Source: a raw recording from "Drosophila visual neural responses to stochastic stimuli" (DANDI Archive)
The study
The authors image neurons of the motion-detection circuit in the optic lobe of living fruit flies during visual stimulation, and alter ion channel expression in single cell types to ask how the timing of their signals relates to the speed tuning of motion detection.

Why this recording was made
It is one of many sessions in the collection, from a female control fly with no manipulation listed (Mi1_GC6f); other files come from flies with altered potassium channels in Mi1. Mi1 neurons, excitatory medulla inputs to T4 cells, express GCaMP6f (grey, brighter when calcium rises). Two-photon imaging, 930 nm excitation, one fluorescence panel. The clip is an excerpt of 195 frames from 0 to 59.69 s, each averaging 4 raw frames (about 0.31 s, taking the stated 13 Hz as correct), so faster changes are blurred. Stored frames appear already motion-corrected, so black margins or jumps may occur; bleaching is uncorrected. Smoothed by 1 px, fixed contrast, enlarged 2x. Scale is not recorded, and orientation may be rotated or mirrored. The session used visual stimuli, but what was shown and when is not stored; horizontal stripes or uniform flicker are probably stray stimulus light. The clip was not chosen for its content and may be uneventful.

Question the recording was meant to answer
How does calcium in unmanipulated Mi1 neurons vary over time during a visual-stimulus session, and where in the imaged field?

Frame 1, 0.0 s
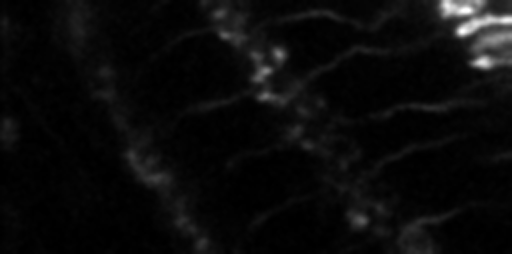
The system is the fly's ON motion pathway, seen through Mi1 neurons in the medulla. From other work, there is one Mi1 per visual column: its soma lies outside the neuropil, and its neurite runs through the layers, branching mainly in M1, M5 and M9-10. L1 releases glutamate and is Mi1's main input. When light increases, L1 hyperpolarizes and Mi1 is released from inhibition, so it depolarizes, admits calcium and excites T4 dendrites in M10. The sign change is not made at one synapse: glutamate-gated chloride channels and GABA-gated ones both shape Mi1's ON response [PMC6845231]. Potassium channels help set how quickly such signals rise and decay, and this control fly shows the unmanipulated case.

Here Mi1 arbors form two oblique, beaded bands, probably two of these layers, with thin, roughly parallel neurites crossing between and beyond them as expected of repeated columns. Without a scale or known orientation, I cannot say which layers they are.

GCaMP6f is dim in the neurites and modestly brighter in varicosities of the middle band. A cluster of thick, blunt-ended processes at one edge is far brighter; these could be heavily labelled Mi1 branches or another cell type with high expression or calcium. A single frame cannot separate calcium from indicator level or process thickness, so this is only a baseline, not evidence of a visual response.

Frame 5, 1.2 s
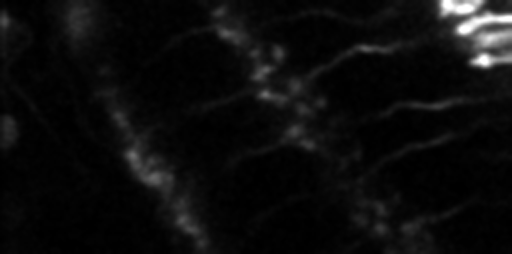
Mi1 signal begins to change in opposite directions in different columns. Between 0 and 1.2 s the varicosity near the middle layer's far end loses about half its signal in small steps, and those toward the layer's opposite end weaken too, with the neurite above them. Over the same second the central patch of the outer layer and one neurite leading to the middle layer's centre roughly double. Exchange between neighbours that keep their positions fits calcium changing column by column as the visual input changes, although a tilted focal plane could also favour one group over another.

A briefer event is laid over this. The thick processes, the middle layer and most neurites dim together at about 0.9 s and recover by 1.2 s, while the outer layer's central patch holds. That exception makes a fall in excitation unlikely; a shared dip in calcium or a small movement of the brain could both cause it. Faint rounded profiles also sharpen at the opposite edge by 1.2 s, so some movement in depth is probable. No change can yet be assigned to an ON response.

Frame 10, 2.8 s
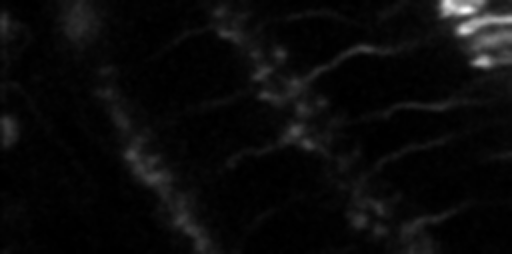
The Mi1 population now shows a fall that looks more like declining calcium than the brief dip at 0.9 s. The thick processes stay bright until about 2.2 s, then lose about a third of their signal by 2.8 s while keeping nearly the same outlines. Over the same time, many varicosities in both arbor layers and several neurites also dim. A decline lasting several hundred milliseconds fits Mi1 losing calcium as light input drops: L1 would depolarize and its glutamate would inhibit Mi1, with GCaMP6f decay adding to the delay. The stimulus time is unknown, so this is a guess.

A drop in excitation alone fits poorly, because the small rounded profile at the edge opposite the thick processes, possibly a soma or a neurite cut across, dims much less than they do, and the far-end varicosity, already weak, does not dim at all. Slow drift out of focus remains possible: a ring of fine processes in the middle layer sharpens at about 1.8–2.2 s, then fades. A repeat of the decline with the same shapes would strengthen the calcium reading.

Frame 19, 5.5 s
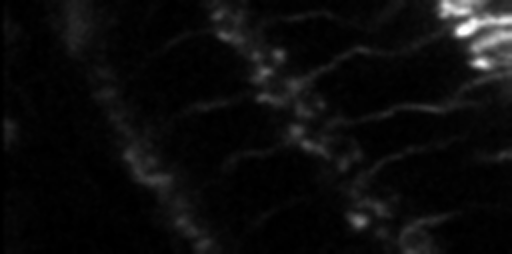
One Mi1 varicosity switches state abruptly: the far-end varicosity, weak since about 1 s, begins to rise at 4.9 s and reaches nearly twice its earlier signal by 5.2 s. In the same step the neurite leading to the middle layer's centre loses more than a third of its signal, the central outer patch weakens and the rounded profile falls. Small varicosities beside the far-end one hardly change and it keeps its place, so calcium entering one column while it falls in another explains this better than a change in excitation. A change in what each column sees is the likely cause, though the stimulus is not recorded.

The brain then moves through focus at 5.5 s, after the switch: a branch near the thick processes emerges and a pale thick process separates clearly. The loss of the rounded profile began a step earlier, so it need not be due to this movement.

Before this, the thick processes recover to 3.4 s, dim to a low at 4.0 s, then brighten sharply by 4.6–4.9 s while keeping nearly the same outlines. A rise within about 0.6 s fits calcium entry after depolarization, if these are Mi1 branches. The rounded profile dims at 3.7–4.3 s and then barely recovers, so my earlier case against an excitation change is weaker for that fall.

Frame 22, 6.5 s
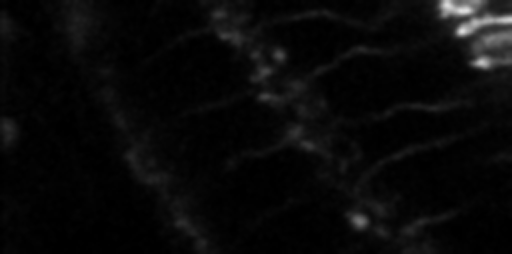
The far-end varicosity keeps the high signal it gained at 5.2 s while most of the Mi1 arbor falls around it, as expected if its column is held active and others are not. From 5.5 to 6.5 s it changes by only a few per cent, whereas the thick processes, the outer layer and the rest of the middle layer lose roughly a quarter to a third. Reduced excitation cannot do this.

The second decline of the thick processes is still a poorer test of calcium than the first, because their shapes change too: one blunt tip narrows and the process beside it becomes paler and hollow-looking. Falling calcium after Mi1 depolarization ends could contribute, with slow GCaMP6f decay stretching it out, but a change of outline means the tissue has also moved through focus.

The thinner structures support movement. The branch beside the thick processes nearly vanishes and the ring in the middle layer fades, while a neighbouring neurite becomes traceable over a longer stretch and the rounded profile at the opposite edge partly returns. The decline has repeated, then, but not with the stable shapes needed to strengthen the calcium reading there.

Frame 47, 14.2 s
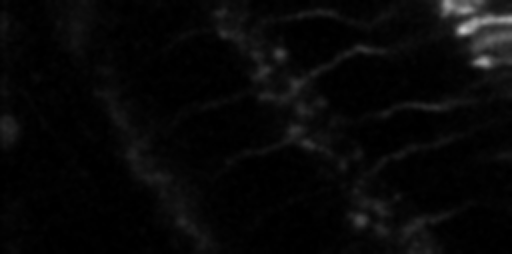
Mi1 columns now take turns: one varicosity stays bright while much of the arbor falls, then the balance reverses. The far-end varicosity holds its raised signal until about 9.5 s, even as the thick processes, both layers and most neurites sink to a low at 8.3 s. It then drops back by 10.5 s and stays weak to 14.2 s. The central varicosities of the middle layer and the neurite beside them do the opposite, more than doubling between 8.3 and 12.0 s. A state that switches on within about half a second, lasts nearly 5 s and ends as other columns rise fits calcium held up by a sustained visual input better than drift. In other Mi1 recordings, a 5 s light step gives a calcium peak and then a plateau [PMC6845231]. Varicosities toward the layer's opposite end recover earlier, from 8.6 s, together with the outer-layer patch across from them.

Movement overlaps this. At 10.5 s the pale process between the thick ones separates, the branch beside them re-emerges and the rounded profile nearly vanishes, as at 5.5 s; this has largely reversed by 11.7–14.2 s. Body or muscle movement could rock the brain this way. From 11.7 to 12.9 s the thick processes fade with similar outlines while the central varicosities hold up better, so the thick processes need not share those columns' input.

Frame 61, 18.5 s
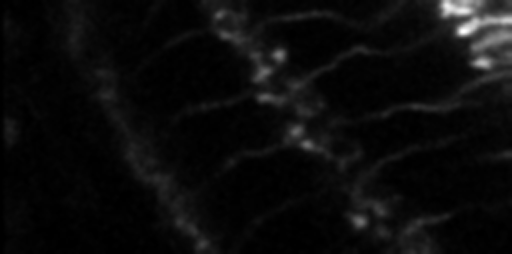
The far-end varicosity switches on again by 15.4 s, about 10 s after its rise at 5.2 s, so its Mi1 column probably follows a repeating visual input. It remains bright to 18.5 s, apart from a dip at 16.3 s when much of the arbor brightens. The central varicosities and their neurite weaken as it rises, as they did in its first bright phase, and those toward the middle layer's opposite end again strengthen late in the phase, at 17.5–17.8 s, with the outer-layer patch across from them. Two layers changing together along the same column are expected of Mi1, whose single neurite serves both.

The brain also seems to rock back to the focal position of 5.5 s, and more weakly of 10.5 s. At 18.5 s the thick processes sharpen and brighten, the pale one between them separates, the branch beside them re-emerges and the rounded profile fades. This does not coincide with a switch of the far-end varicosity, which suits irregular body or muscle movement. Both arbor layers brighten in the same step, so calcium and focus cannot be separated there, but the opposite-end varicosities were already bright before the thick processes sharpened.

Much of the arbor also brightens at 16.3 s and dims at 16.9 s, a reminder that short shared fluctuations continue beneath the slower exchange.

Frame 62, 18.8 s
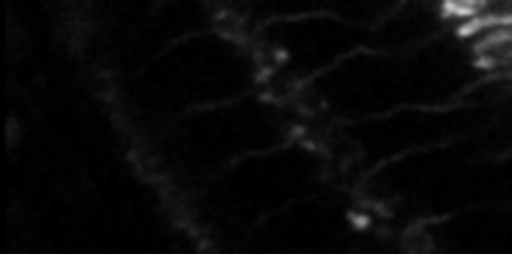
Much of the Mi1 arbor loses signal within a single 0.3 s step, ending the shared rise at 18.5 s almost as soon as it peaked. The thick processes, most neurites and both arbor layers dim together, although the pale process stays separate and the branch beside the thick processes is still traceable. The brain has therefore not fully left the focal position it reached at 18.5 s. Falling calcium, perhaps as L1 inhibition returns, could contribute, since GCaMP6f can fade appreciably in this time. However, softer edges and the loss of a faint side branch on one neurite suggest a small focal shift too.

The far-end varicosity brightens by about a quarter meanwhile, so lower excitation alone does not fit, even though the rounded profile dims slightly with the arbor. It has been bright almost continuously since 15.4 s, so this step adds to a lasting raised state. Calcium in a column that is still being driven would behave this way; the small rise itself could also come from the varicosity lying at a slightly different depth.

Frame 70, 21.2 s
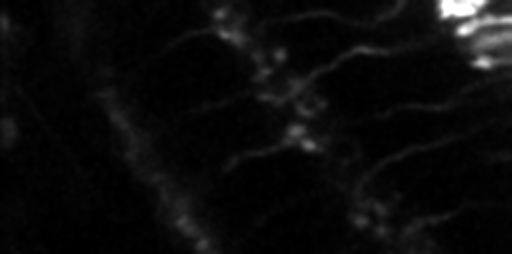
Mi1 activity shifts from the far-end column to the centre of the field. The far-end varicosity stays bright to 20.0 s, then falls by about a third by 20.6 s, about 10 s after its previous drop. As it falls, the neurite leading to the middle layer's centre doubles by 21.2 s; the paired varicosities there, the facing part of the outer layer and the broadest thick process climb with them in steps from 20.3 s. The change is too quick and too local for slow drift. Calcium falling in one column while it rises in neighbours, as the visual input switches, is the best explanation. Release from L1 inhibition could drive the rise, but without stimulus times I cannot say whether it follows light coming on.

The brain has also left the focal position of 18.5 s: the branch beside the thick processes fades, the rounded profile returns and a faint oblique fibre emerges near it. The ring of fine processes in the central middle layer looks sharper by 21.2 s, which depth or brighter varicosities could explain. The broadest thick process reaches about its brightest yet while the blunt tips remain below their level at 1–2 s, so the thick processes do not change as one unit.

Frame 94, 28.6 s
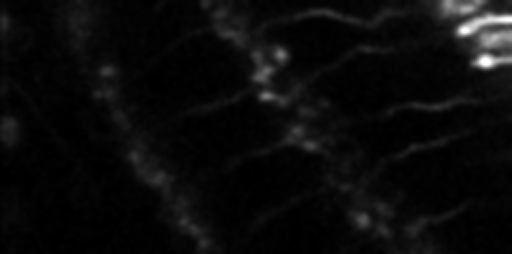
Mi1 activity passes back to the far-end column at 25.2 s, on the 10 s schedule of its earlier rises at 5.2 and 15.4 s. Its varicosity is weak from 21.2 to 24.9 s, nearly doubles in one 0.3 s step and stays bright to 28.6 s. Around that step the neurite leading to the middle layer's centre loses half its signal, and the broadest thick process continues a fall that began after 21.5 s. The central paired varicosities weaken from their peak at 21.5 s, while those toward the middle layer's opposite end, the neurite above them and the facing outer-layer patch build up to 28.6 s. Repeated, precisely timed exchange between columns fits stimulus-driven calcium far better than a slow drift in depth. Which columns are seeing more light is not known.

The brain also rocks through its familiar focal position just before the switch: at 24.9 s the pale process separates and the branch beside the thick processes emerges, both largely reversed by 26.2 s. The rounded profile is weak here too, but it has fallen at earlier switches of the far-end varicosity, so focus need not be the only cause.

Between 27.4 and 28.6 s the blunt tips, several neurites and the outer layer brighten together. Calcium entry could contribute, but the rounded profile brightens too, so focus or excitation remains possible.

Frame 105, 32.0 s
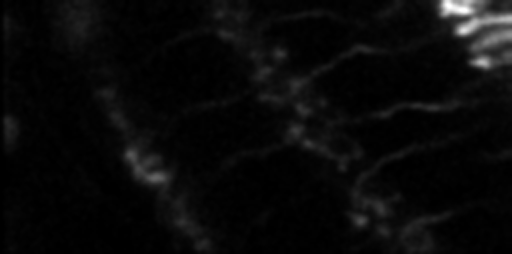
Mi1 activity switches again: the far-end varicosity, bright since 25.2 s, falls by nearly half between 29.8 and 30.8 s, close to 10 s after its last fall. The varicosities toward the middle layer's opposite end also weaken from 30.2 s, and the facing patch of the outer layer follows by 31.4 s. In exchange, the neurite leading to the middle layer's centre doubles by 31.1 s, the broadest thick process recovers and a hooked cluster in the outer layer becomes the layer's brightest part. Three such reversals on the same timing make a stimulus that alternates about every 5 s the likely driver, so what I called a slow drift up to 28.6 s need not have been one.

Some change of plane also occurs. By 32.0 s the pale process becomes a distinct curved fibre, a neurite can be followed around a bend into the middle layer's far end, and the ring of fine processes sharpens.

The blunt tips behave partly on their own. At 30.8 s they and the middle layer dim while most of the outer layer holds, so excitation alone fits poorly; the tips recover by 31.4 s with nearly the same outlines, then dim by 32.0 s. Brief calcium entry after release from L1 inhibition could do this, if they are Mi1 branches, but a small focal shift could too.

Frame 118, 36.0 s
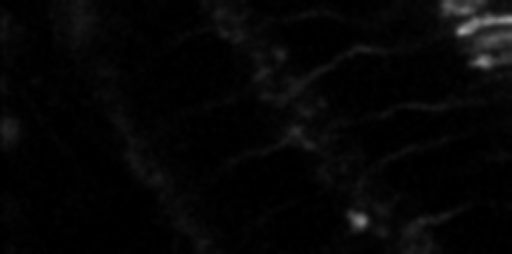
Most of the Mi1 arbor ends this interval with lower signal, while one column switches the other way. The far-end varicosity, weak from 32.0 to 34.8 s, brightens at 35.1–35.4 s, again 10 s after its last rise at 25.2 s, and stays bright at 36.0 s. Local calcium entry driven by a repeating visual input fits best, since a depth shift would have to recur on the same timing.

Much of the arbor peaks at 33.2 s, dims by 33.8 s and partly recovers. By 36.0 s the thick processes, both arbor layers and most neurites have dimmed again, yet the blunt tips and neurites keep nearly the same courses and outlines. The last step, from 35.7 to 36.0 s, is a good candidate for falling calcium, because the far-end varicosity does not dim at all; lower excitation would have dimmed it too. Renewed L1 inhibition could lower Mi1 calcium this way, although a fall shared by so many columns could also include a small shift in depth.

The broadest thick process and the outer layer's hooked cluster fade from 33.8 s, before both the switch and the final drop. They may follow a different column, or movement may contribute.

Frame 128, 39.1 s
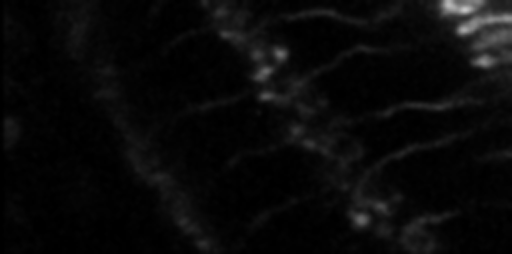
Mi1 signal recovers from the low at 36.0 s, but mainly in some columns. The far-end varicosity stays bright throughout, as in its earlier bright phases. By 39.1 s the varicosities toward the middle layer's opposite end and the neurite above them have nearly tripled, and the facing patch of the outer layer has doubled. The neurite leading to the middle layer's centre ends no brighter than it began, and the hooked part of the outer layer recovers only partly. The same columns also rose late in the bright phases before 18.5 and 28.6 s, which supports a repeating, column-specific input.

Short fluctuations run across this recovery. Both arbor layers and many neurites brighten at 36.9–37.2 s, dim at 37.5–37.8 s, brighten at 38.2 s and again by 39.1 s. The rounded profile shares the first rise and fall but the far-end varicosity rises as the arbor dims, so excitation is not the common cause; calcium shared across columns or small movements could be. Movement contributes at 38.2–38.5 s, when the pale process separates and the branch beside the thick processes emerges, while the rounded profile nearly vanishes. These changes have partly reversed by 39.1 s, though the neurite bending into the middle layer's far end and the ring are then clear, much as at 32.0 s.

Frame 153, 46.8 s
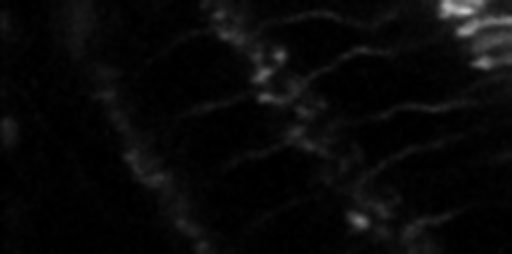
Mi1 activity passes through a full half-cycle: the far-end varicosity drops at 40.3 s, stays weak until 44.9 s and rises again at 45.2 s, each about 10 s after its previous fall and rise. Its column therefore keeps to the same alternation, which a regular visual stimulus explains best.

The rest of the arbor rises together as the varicosity drops at 40.3 s, then columns part ways. Those toward the middle layer's opposite end, with the neurite above them, fade by 45.2 s. The neurite running to the bend at the layer's far end also fades, while its neighbour stays bright until 44.3 s. The neurite leading to the middle layer's centre holds up until about 45 s, and at 43.1 s the hooked part of the outer layer brightens. Calcium gained and lost column by column could produce this, with slow tilt as a lesser possibility.

Around 45.5 s the thick processes, both layers and most neurites are dim, then partly recover by 46.8 s, with the opposite-end columns leading. The far-end varicosity brightens throughout this drop, arguing against reduced excitation. The branch beside the thick processes emerges and the rounded profile fades, as in earlier focal shifts, but those shifts usually brightened the thick processes, so movement does not explain everything.

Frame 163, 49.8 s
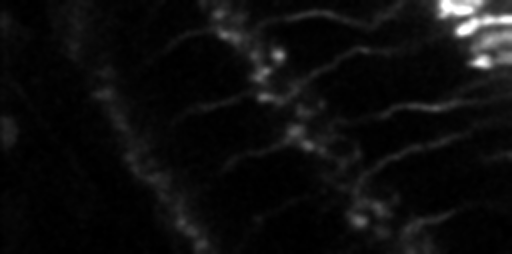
Mi1 signal rebounds after the earlier fall, and calcium entry is a plausible part of it, particularly toward the middle layer's opposite end. There the varicosities, the neurite above them and the facing part of the outer layer are among the strongest risers, as they have been late in earlier bright phases of the far-end varicosity. That varicosity itself remains bright from 46.8 to 49.8 s, as expected at this point of its 10 s alternation.

A first shared rise ends with much of the arbor dim at 48.0–48.3 s. The blunt tips then climb to their brightest since the middle of the movie by 49.8 s, with nearly unchanged positions and outlines. If they are Mi1 branches, release from L1 inhibition could drive such a rise over about 1.5 s, though a single brief ON response would probably be faster.

The outer layer stays weak through 49.5 s and brightens mainly by 49.8 s. In that last step the far-end varicosity weakens slightly while almost everything else gains, so greater excitation alone does not fit. Movement still contributes: the pale process separates, the branch beside it becomes traceable, and the neurite bending into the middle layer's far end reappears over a longer stretch. The rounded profile persists at 49.8 s, so this is not a full return to the 5.5 s position.

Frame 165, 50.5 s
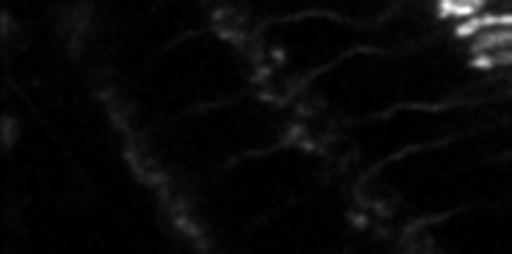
The far-end Mi1 column switches off on schedule: its varicosity falls at 50.2–50.5 s, about 10 s after its drops at 30.2–30.5 and 40.3 s. The varicosities toward the middle layer's opposite end, the neurite above them and the facing part of the outer layer lose nearly half their signal in the same two steps. These columns had risen late in the bright phase, so falling calcium as the visual input changes is the best reading.

Much of the rest of the arbor also gives back the rise that peaked at 49.8 s. The blunt tips dim at 50.2 s and more at 50.5 s, while keeping nearly the same courses and outlines, and GCaMP6f decay over several hundred milliseconds would fit this. The outer layer fades through both steps, but its lower and hooked parts and the broadest thick process lose much less than the opposite-end columns. The rounded profile hardly changes after 50.2 s. Unequal losses of this size argue against lower excitation across the whole field. A small tilt could add to them, because the ring of fine processes becomes faint.

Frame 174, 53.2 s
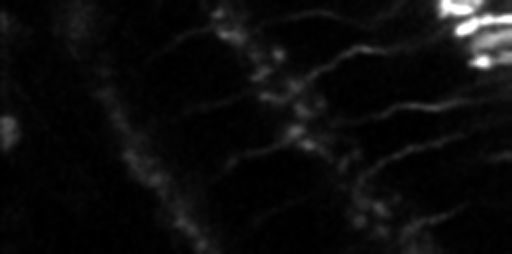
Mi1 activity moves to the centre of the field while the far-end varicosity remains in its weak phase. By 52.3–52.6 s the hooked part of the outer layer, the paired varicosities in the middle layer and the neurite leading to them are brighter, and the rounded profile climbs to its highest level so far by 53.2 s. The varicosities toward the middle layer's opposite end stay low. This is the arrangement seen in earlier weak phases of the far-end varicosity, so column-specific calcium following the alternating stimulus is a good explanation.

The blunt-tipped processes complete another fall and rise with nearly unchanged outlines, which makes calcium a good candidate for part of this cycle too. After a small rebound at 51.1 s, they fade to a low at 51.7–52.0 s, begin recovering at 52.3 s, then brighten steeply by 52.9 s and a little more by 53.2 s. If the tips are Mi1 branches, release from L1 inhibition could drive that entry, though stimulus timing remains unknown.

The outer layer leads the tips and weakens as they finish rising, so stronger excitation alone cannot explain the change. Depth may contribute, since the ring of fine processes reappears at 52.6–52.9 s.

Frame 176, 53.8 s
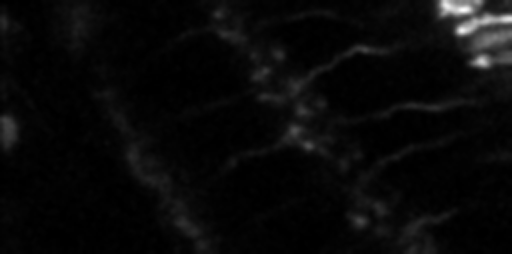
Much of the Mi1 arbor loses signal soon after the rise that ended at 53.2 s, and falling calcium is a good candidate for part of the loss. The blunt-tipped processes dim only slightly by 53.5 s and more by 53.8 s, with nearly unchanged outlines, while many neurites weaken along the same courses. If the tips are Mi1 branches, renewed L1 inhibition could end calcium entry, leaving GCaMP6f to decay over several hundred milliseconds; stimulus timing remains unknown.

The outer layer loses most of its signal in the first step, before the tips' larger drop. The rounded profile stays near its highest level through 53.5 s, and the neurite leading to the middle layer's centre barely changes in the second step, so weaker excitation across the field is not enough. The far-end varicosity gains a little at 53.5 s and is back to its low level at 53.8 s; it remains in the weak phase that began at 50.5 s. This short shared fluctuation therefore runs beneath the slower alternation between columns without changing its phase. A slight tilt could contribute, since fine processes around the far end of the middle layer lose definition.

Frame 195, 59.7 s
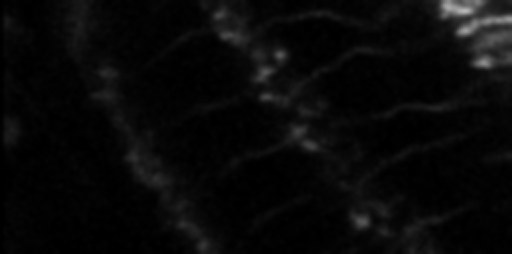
The far-end Mi1 column switches on once more, rising at 55.1–55.4 s as its 10 s alternation predicts. In the same steps the rounded profile, at its highest from 53 to 55 s, falls by more than half by 56.0 s, and the neurite leading to the middle layer's centre does the same. The far-end varicosity stays raised until 58.8 s apart from a dip at 56.6–56.9 s. By 59.1–59.7 s the patch of the outer layer facing the middle layer's opposite end brightens strongly. Calcium changing in opposite directions in different columns, at regular intervals, is the best reading.

The arbor also passes through one more shared rise and fall. The blunt tips and several neurites weaken through 56.3 s, brighten at 56.6 s along with much of the middle layer, then dim by 58.8 s. The tips hold their signal until about 57.8 s, after the neurites and outer layer have begun to fade. If the tips are Mi1 branches, slower calcium clearance there could explain the lag, but so could depth. Movement is supported at 56.6 s by the branch beside the thick processes emerging.

Across the minute, control Mi1 signal carries two patterns: irregular fluctuations shared by many structures, and a 10 s alternation that differs by column. The second is probably a visual response, although without the stimulus record I cannot say which phase was light.

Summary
Mi1 neurons relay ON signals to T4. From other work, light increments hyperpolarize L1, Mi1 is freed from inhibition through glutamate- and GABA-gated chloride channels [PMC6845231], depolarizes and admits calcium, while potassium channels help shape the time course. Here, GCaMP6f shows two beaded arbor layers, roughly parallel neurites and a much brighter cluster of thick processes whose identity is uncertain.

The clearest event is a regular alternation. One varicosity near the middle layer's far end steps up near 5, 15, 25, 35, 45 and 55 s and falls back near 10, 20, 30, 40 and 50 s; its bright phases average about 1.7 times its weak ones. The middle layer's centre, its neurite, most of the outer layer, the broadest thick process and the rounded profile tend to do the opposite. Columns toward the middle layer's opposite end, with the outer-layer patch facing them, build up late in each bright phase. Over this run irregular, shared fluctuations of 0.3–2 s, slower changes in the blunt tips, and brain movement through focus, clearest at 5.5, 18.5 and 24.9 s.

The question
The movie answers this largely. Control Mi1 signal varies in two ways. Many structures fluctuate together over fractions of a second to a few seconds, and individual columns alternate with a period of 10 s, in opposite phases in different parts of the field. The alternation is probably a calcium response to a stimulus changing about every 5 s. It recurs in all six cycles and changes sign between neighbouring columns. Middle- and outer-layer patches along one column vary together, and structures that best show focal shifts, the branch and the ring, do not follow it. Another recording from the same fly has the same 10 s cycle. In other Mi1 recordings 5 s light steps give a peak and plateau [PMC6845231], much like the far-end varicosity. Without stimulus times I cannot say which phase was light. The shared fast changes remain ambiguous between calcium and movement, but not excitation alone, because the far-end varicosity often does not follow them.

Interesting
1. Columns alternate in opposite phase. Their receptive fields could lie on parts of the display that brighten at opposite times, or some could be suppressed when light falls in their surround. Moderate to high confidence in the alternation, low in its cause; aligning it with the stimulus record and mapping each column's receptive field would decide.

2. The thick processes, middle layer and outer layer follow one another along the neurites, so they could be Mi1's three arbor zones, M1, M5 and M9–10, in either direction. Varicosities in the middle layer share their time course with the facing outer-layer patch much more than with neighbouring columns, which supports this for those two layers. Low to moderate confidence; a depth stack with a calcium-insensitive red marker and a layer stain would test it.

3. The blunt tips hold signal until about 57.8 s after neurites and the outer layer fade, perhaps because calcium clears more slowly there. Moderate confidence in this single lag, low in its cause; repeated flashes with ratiometric imaging could compare decay, then be repeated with potassium channels altered.

